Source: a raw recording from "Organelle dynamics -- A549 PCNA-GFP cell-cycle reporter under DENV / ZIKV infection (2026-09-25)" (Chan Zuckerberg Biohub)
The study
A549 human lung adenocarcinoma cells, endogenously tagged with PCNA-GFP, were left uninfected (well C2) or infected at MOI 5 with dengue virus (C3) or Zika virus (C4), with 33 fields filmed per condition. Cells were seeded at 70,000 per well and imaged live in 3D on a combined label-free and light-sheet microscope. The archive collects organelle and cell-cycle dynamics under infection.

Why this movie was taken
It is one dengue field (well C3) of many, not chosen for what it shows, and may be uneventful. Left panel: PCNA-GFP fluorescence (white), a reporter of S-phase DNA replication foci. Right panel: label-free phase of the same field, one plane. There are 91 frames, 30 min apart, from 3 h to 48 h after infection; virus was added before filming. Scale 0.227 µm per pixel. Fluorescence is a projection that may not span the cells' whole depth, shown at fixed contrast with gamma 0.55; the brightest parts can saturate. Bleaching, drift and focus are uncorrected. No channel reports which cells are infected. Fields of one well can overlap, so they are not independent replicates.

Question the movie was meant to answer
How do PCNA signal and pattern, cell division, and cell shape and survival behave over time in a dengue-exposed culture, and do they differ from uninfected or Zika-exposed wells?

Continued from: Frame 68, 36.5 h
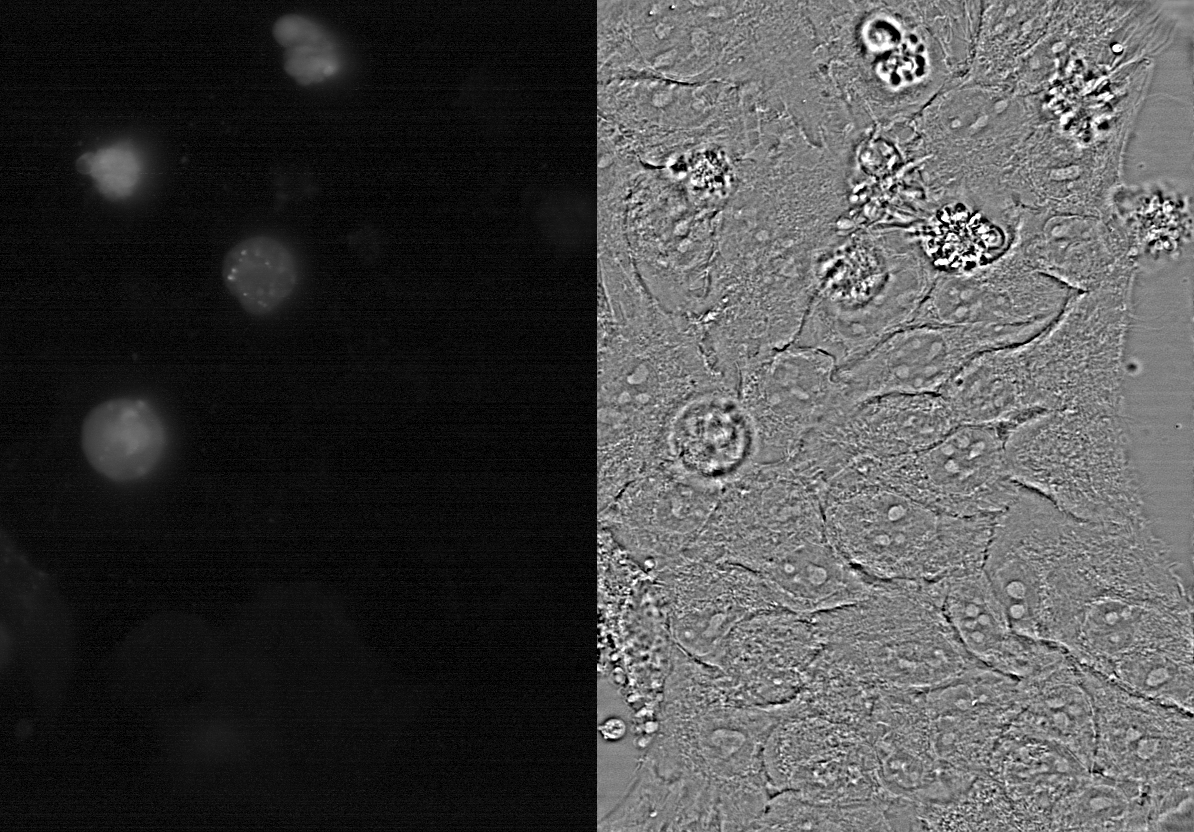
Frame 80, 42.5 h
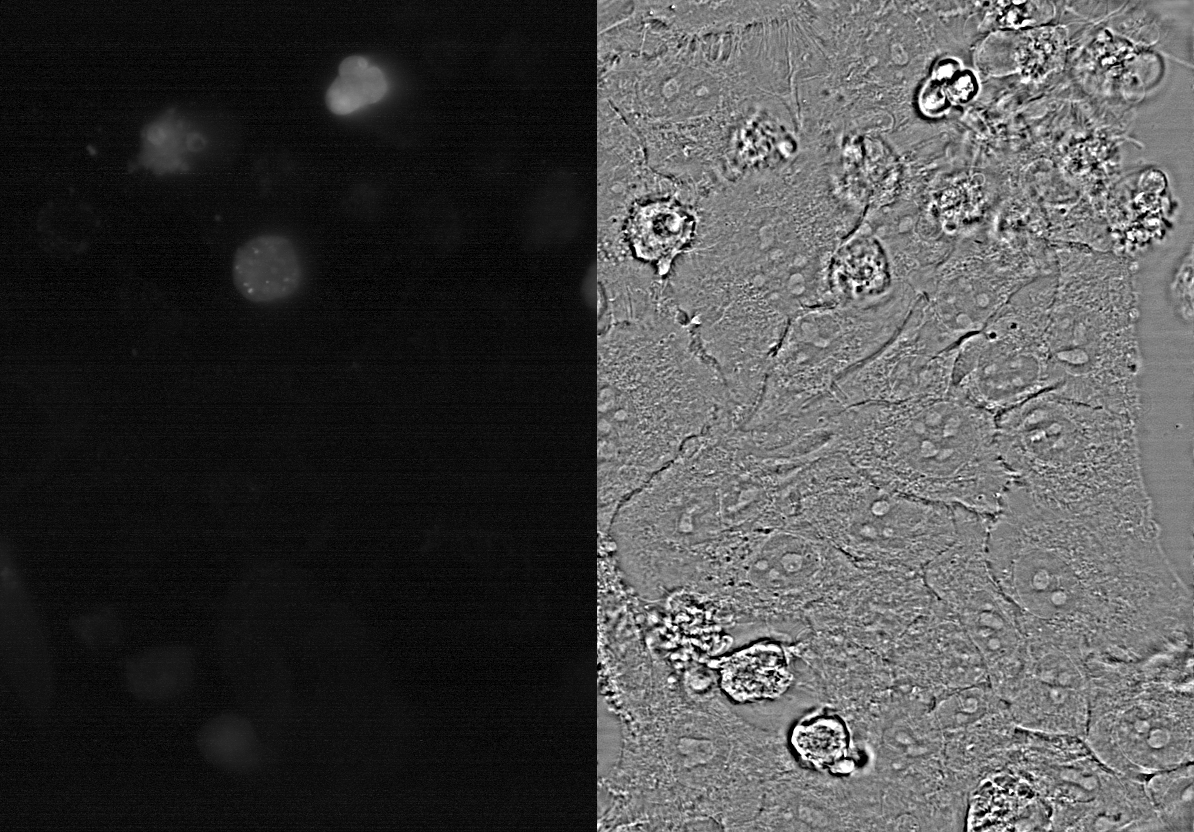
Death is now spreading quickly among weakly labelled and unlabelled cells. Near the upper free margin several more blistered bodies appear by 38.0 to 40.5 h, and older corpses join the cluster. Low in the sheet one cell collapses by 38.0 h and two more by 41.5 h; these stay compact, with faint PCNA throughout. A large blistered mass also lies near the lower free margin at 38.0 h, either a collapsed cell or remains drifting over the sheet. Another cell, high in the sheet away from the margin, contracts into a blebbed body by 42.0 h, too recently to exclude recovery. This further weakens the reporter-only explanation; late dengue cytopathology or cumulative light stress both fit.

The G1 sister's corpse inflates a smooth blister by 37.5 h. Dim, even PCNA fills it while brighter material stays in the shrunken remnant, so water is probably entering behind a membrane that still holds protein. The body drifts over the sheet and out of its interior. Another reporter corpse swells a similar blister by 41.5 h, then dims and turns ragged by 42.5 h, as if it ruptured. The speckled corpse barely changes, so its residual PCNA is probably trapped or aggregated.

Many neighbours remain spread with intact nucleoli. A weakly labelled cell rounds at 37.5 h, elongates at 38.0 h and gives way to two dim PCNA areas by 38.5 h, one still blebbing, so it may have divided.

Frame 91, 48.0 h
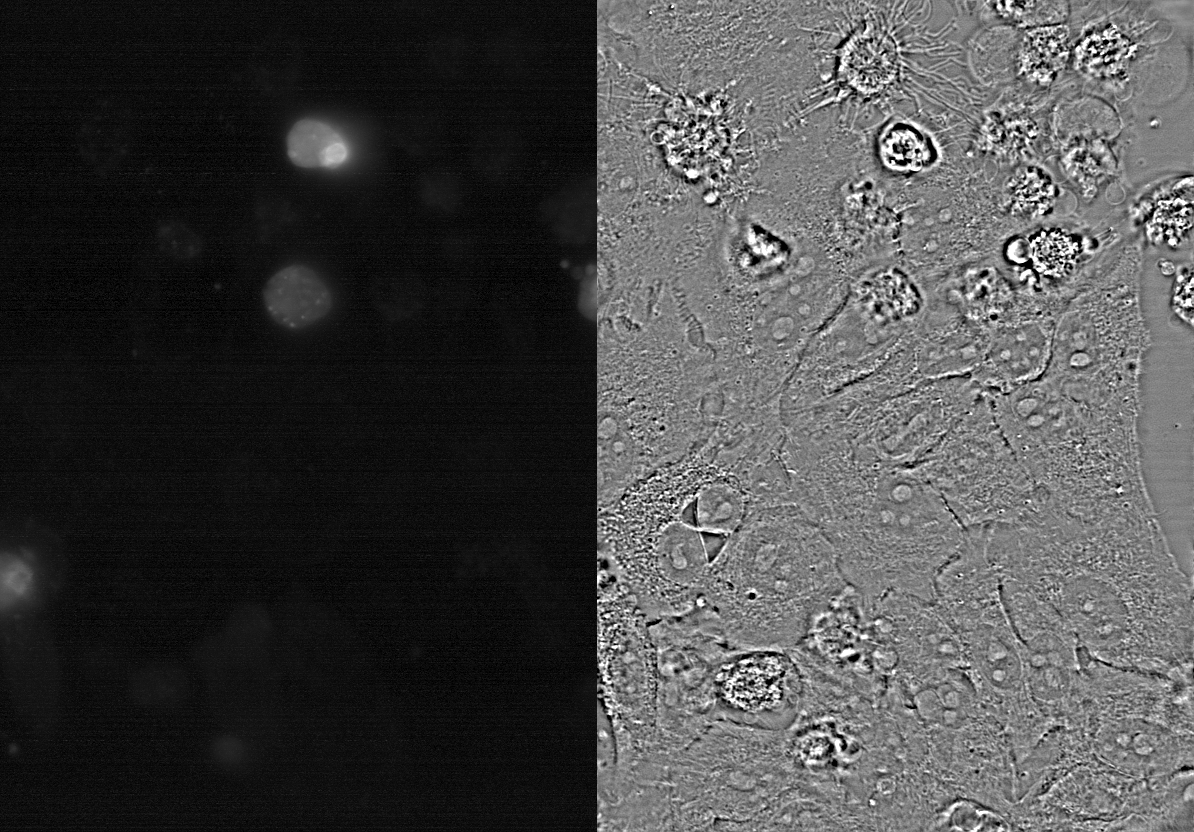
Death continues through 48 h, mostly among cells with little PCNA, but division has not stopped. An unlabelled cell in the middle of the sheet loses its nuclear outline by 45.0 h and rounds on retraction fibres at 45.5 h. Two touching daughters lie in its place by 46.0 h, and both have nucleoli again by 47.5 h. So at least one cell can still finish mitosis late in the culture.

The cell that contracted high in the sheet at 42.5 h never respreads and stays a compact body, confirming its death. A further cell low in the sheet collapses by 44.0 h and stays blistered. Another high in the sheet retracts by 47.0 h, and one near the free margin collapses by 47.5 h and blebs. A cell beside the upper cluster rounds at 47.0 h on long retraction fibres and then shrinks with a rough outline, so early death is more likely than mitosis.

The ragged reporter corpse is gone by 43.5 h, probably detached. Another corpse's lobes rearrange into a smooth body with one PCNA-bright inclusion, so its membrane probably still retains protein. The speckled corpse barely changes.

Many cells remain spread with intact nucleoli. Here, replication and division came first and death dominated later. That fits dengue cytopathology; two uninfected fields filmed the same way gathered no such corpses, although no marker shows which cells here were infected.

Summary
PCNA clamps load at replication forks, so this reporter shows S phase as nuclear foci and mitosis as PCNA released through the cell. The lowest reporter cell was replicating at 3 h, entered G2 by 10.5 h and divided by 14.5 h. The upper cell entered S phase near 5 h, replicated for about 12 h, and divided by 19.5 h. The middle cell stayed diffuse and never divided. None of the four daughters showed S-phase foci.

Death began at about 22 h, in one reporter cell and one unlabelled cell, with blebbing and collapse, probably apoptosis. The middle cell died by 23.5 h, and every strong reporter lineage had collapsed by 33 h. Some corpses later swelled, and some dimmed, which suggests secondary necrosis. Weakly labelled and unlabelled cells divided often until about 36 h and at least once more at 46 h, but more of them died from 33 h on. By 48 h many corpses lay among cells that remained spread with intact nucleoli.

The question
This movie answers the question partly. Within the field, replication patterns progressed in order and mitoses were completed after virus addition (3 to 19.5 h), so there was no general early block. Deaths then accumulated: the 22.5 h frame shows the first, 28.5 h a vacuolated survivor, and 48 h widespread blistered bodies. Divisions became rarer after about 36 h but did not stop.

The PCNA record rests on three starting cells and ends with their deaths, so late S phase cannot be judged. In two uninfected fields filmed the same way, reporter cells still showed S-phase foci or divided after 45 h, and no lasting blistered corpses were seen. A second dengue field and a Zika field did gather corpses, while some of their reporter cells survived to 48 h. This makes light stress or background death alone less likely. With one or two fields per condition and no infection marker, it does not prove dengue cytopathology.

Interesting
1. The upper cell's daughters never concentrated PCNA in their nuclei, one of them for about 13 h, although nucleoli reappeared (22.5 and 28.5 h). Its nuclear signal stayed at about 0.7 to 1.0 times the cytoplasmic signal, whereas daughters in an uninfected field concentrated PCNA within an hour or two. Defective import or a leaky envelope could explain this. In DENV-2-infected A549 cells the import adaptor KPNA2, the pore protein NUP210 and lamin B1 were reduced [PMC3966871]. I am confident of the pattern but not the cause. An NLS-tagged fluorescent protein and lamin or nuclear-pore staining would test it.

2. The surviving G1 sister formed large PCNA-free spaces around an intact nucleus (25.5 to 28.5 h), which partly receded before death. Small compartments also opened briefly around an unlabelled cell (33 to 34 h). Swollen ER or endosomes are possible; Zika causes ER-derived vacuoles and paraptosis-like death [PMC6971992]. Vacuolation is likely, but a link to dengue is only a guess. ER and endosome markers combined with viral NS3 or dsRNA staining would test it.

3. Strong reporter cells died before most dim neighbours, and neither the middle cell nor any daughter was seen to enter S phase. High PCNA-GFP or light alone is a weak explanation, because bright reporter cells in the uninfected fields kept cycling. Infection could cause a G1 arrest: CDK4 and CDK2 were reduced in DENV-2-infected A549 cells [PMC3966871]. Confidence is low with three lineages. Varying the light dose with and without virus, with p21, cleaved caspase-3 and viral-antigen readouts across GFP levels, would help.

